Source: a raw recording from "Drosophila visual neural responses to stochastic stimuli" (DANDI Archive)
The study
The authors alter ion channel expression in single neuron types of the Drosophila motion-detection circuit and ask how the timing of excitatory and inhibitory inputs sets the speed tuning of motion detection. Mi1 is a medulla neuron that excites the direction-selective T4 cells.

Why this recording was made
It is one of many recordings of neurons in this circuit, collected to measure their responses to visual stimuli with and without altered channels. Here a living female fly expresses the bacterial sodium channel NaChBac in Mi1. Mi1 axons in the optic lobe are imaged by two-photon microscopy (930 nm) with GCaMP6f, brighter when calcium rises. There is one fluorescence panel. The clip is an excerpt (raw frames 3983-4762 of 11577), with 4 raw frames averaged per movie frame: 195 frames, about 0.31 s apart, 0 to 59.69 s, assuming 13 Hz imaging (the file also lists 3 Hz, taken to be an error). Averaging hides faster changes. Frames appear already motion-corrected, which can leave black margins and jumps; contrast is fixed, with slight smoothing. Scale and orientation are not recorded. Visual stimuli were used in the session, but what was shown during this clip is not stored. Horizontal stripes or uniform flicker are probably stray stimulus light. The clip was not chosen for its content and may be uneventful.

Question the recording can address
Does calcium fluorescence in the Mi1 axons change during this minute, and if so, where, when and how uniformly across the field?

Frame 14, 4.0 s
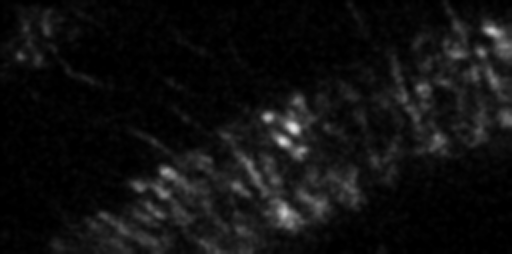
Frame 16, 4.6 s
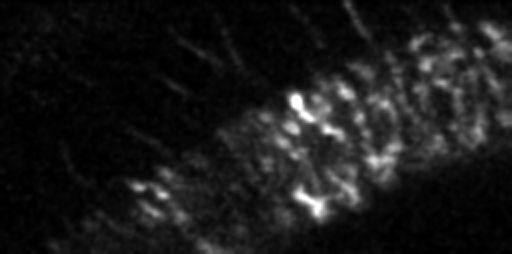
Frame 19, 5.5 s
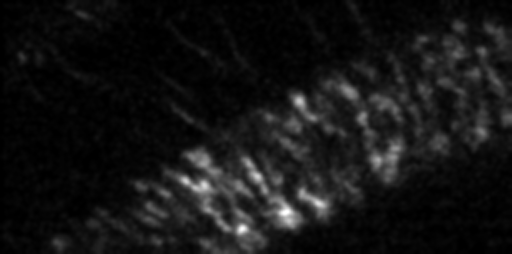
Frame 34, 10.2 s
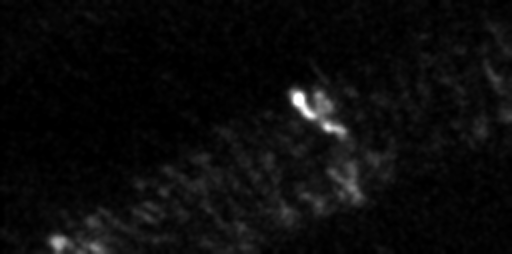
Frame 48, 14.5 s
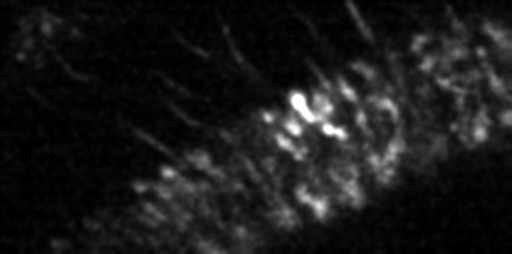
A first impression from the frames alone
An ordered sequence of columns, not just a brightness rise, seems to replay in most cycles. Seen in the frames: the round spot and thin process are visible at 3.4, 13.5, 23.7 (weaker), 33.8 and 44.3 s, about 33 frames apart. The kinked process is strong at 4.6, 14.5, 24.3, 34.5 and 54.5 s. The diagonal process becomes prominent after it at 5.5, 15.4, 25.5 and 55.1 s. From the notes, at other phases the kinked process and narrow-end swelling are active at 10.2, 20.9, 40.3-40.6 and 49.8-50.2 s, and the kinked and diagonal processes are bright together at 7.7, 17.8, 37.5-37.8 and 48.3 s. Inference: a frozen spatiotemporal stimulus would produce this, and the kinked-to-diagonal handover that the notes judged inconsistent may be consistent within one phase of the cycle. Replay is imperfect: 6.8 and 16.9 s look different, as do 28.9 and 39.1 s.

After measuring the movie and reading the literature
Ten-second replay is real; named column order isn't
In this fly's Mi1 axons a pattern of calcium activity partly returns every 10 seconds, most likely because a visual stimulus repeats, but the proposed order of three named columns does not hold, because one of them does not repeat with the cycle.

Mi1 neurons carry brightness-increase signals, column by column, to the motion-detecting T4 cells. The first reader proposed that three identifiable columns replay in order about every 33 frames. The order fails: the kinked-to-diagonal handover goes the right way in 4 of 6 cycles and reverses in 2, and equally large average handovers occur at unrelated phases. The diagonal process (cross-cycle r -0.05), its swelling (-0.10) and the thin process (0.11, at its 95% null) do not clearly repeat; the round spot is marginal (0.19) and loses it when common brightness is removed (0.03). Only the kinked process among them follows the cycle, peaking at phase 14-14.5 in 5 of 6 cycles.

The field as a whole does replay. Its pattern recurs at lags near 33, 65, 98 and 130 frames, best at 32.5-33 frames, or 10 s, beyond 2,000 rotated-cycle controls. Brightness alone is not enough: with global fluorescence regressed from each pixel the replay remains (0.066, p=0.001), positive in 14 of 15 cycle pairs, and does not depend on the frames where focus shifted. Much of it is shared brightening, however: 71% of tiles repeat before global removal and 18% after.

Replay is strongest for about 2.5 s, with a second event about 5 s later. Outside both it is weak but above chance (0.040, p=0.002), though separate segments are not individually significant (p=0.19 and 0.06). Within the window a small order repeats (p=0.012), a stagger of a frame or two.

The 10-s replay occurs in 4 of 5 other movies, two NaChBac and two slowpoke flies, and is absent in the one that begins a recording, which shows a 4-s cycle instead. The others are mostly alternating 5-s states. I infer an external visual schedule. Whether the stimulus is a repeated switch with fresh noise or a film repeated throughout is untested, because no stimulus log exists; I favour switches at about 60%. These flies all carry altered channels, so nothing is said about normal Mi1.

A 5-s ON, 5-s OFF protocol with an onset transient in Mi1 terminals is already in print (PMC13211874). The source paper could not be opened. What remains is a modest difference between columns in how reliably they follow the cycle. One column fires at fairly regular 1.8-s intervals off the cycle, but similar tile rhythmicity appears in a slowpoke fly and local visual drive is not excluded. The excerpt gives six cycles, averaging hides order below 0.3 s, and one plane may mix neighbouring cells.

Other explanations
1. A frozen spatiotemporal stimulus repeated through all 10 s, as the reader inferred. For: replay outside the switches p=0.002, 14 of 15 cycle pairs positive; order within the window p=0.012. Against: phases 0-13.5 and 22-28.5 alone are not significant (p=0.19, 0.06); diagonal, swelling and thin process do not repeat. About 30%.
2. Switches plus fresh noise each cycle, a form of the best explanation. For: median tile correlation only 0.38, dataset title says stochastic. Against: the same weak replay outside the switches. Untested.
3. Brightness-driven pattern: brighter frames look alike. For: tiles above null fall from 71% to 18% after global removal; kinked falls from 0.35 to 0.13. Against: field replay survives pixelwise regression (p=0.001). It contributes, but under 10% as the whole cause.
4. Intrinsic rhythm. Against: same 10.0 s in several flies and genotypes, absent in one clip. Under 3%.
5. Motion, focus or stray light. For: a focal change around frames 85-112; dim background tracks global signal, r 0.44. Against: replay is larger without those frames (0.082). Under 5%.
6. Selection of matching still frames, for the named order only: about 80%.

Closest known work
Nearest: PMC13211874 (opened): Mi1 axon terminals with GCaMP6f, 5-s ON and 5-s OFF full-field flashes, 10-s epoch; transient at light onset, then a plateau, baseline at offset. Same: cell type, indicator, 10-s timing, transient. Differs: other laboratory, no NaChBac, known stimulus, responses averaged over cells. What is left as new is only that single columns in one field differ in how reliably they follow the cycle. 
PMC10256145 (opened): Mi1 and Tm3 responses to 1-s steps change with a dynamic surround; no 10-s replay. 
PMC12487611 (opened): NaChBac commonly gives long plateau depolarisations and can raise or lower excitability; Kenyon cells, not Mi1. 
PMC8967382 and PMC8371135: found in searches, not opened.

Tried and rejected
Misplaced boxes: checks ignored the 26-px label strip in the montage; named-column values from them are discarded in favour of checks. Field and tile results (pixel parts of 19 and 32) do not use the boxes. Checks stopped on script errors. 
Excerpting and averaging: the clip is 780 of 11,577 raw frames, so only six cycles; four-frame averaging cannot show order finer than about 0.3 s, and smoothing and motion correction blur columns. None of these makes a 10-s spatial pattern by itself. Aliasing of a stimulus near 3.25 Hz was not testable here, but averaging would suppress it strongly. A single optical plane mixes overlapping processes, so a box is not proven to be one cell. 
Common absolute phase across flies: switches lie near phases 3-5 and 19-20 in several, but shapes differ, so it is not claimed.

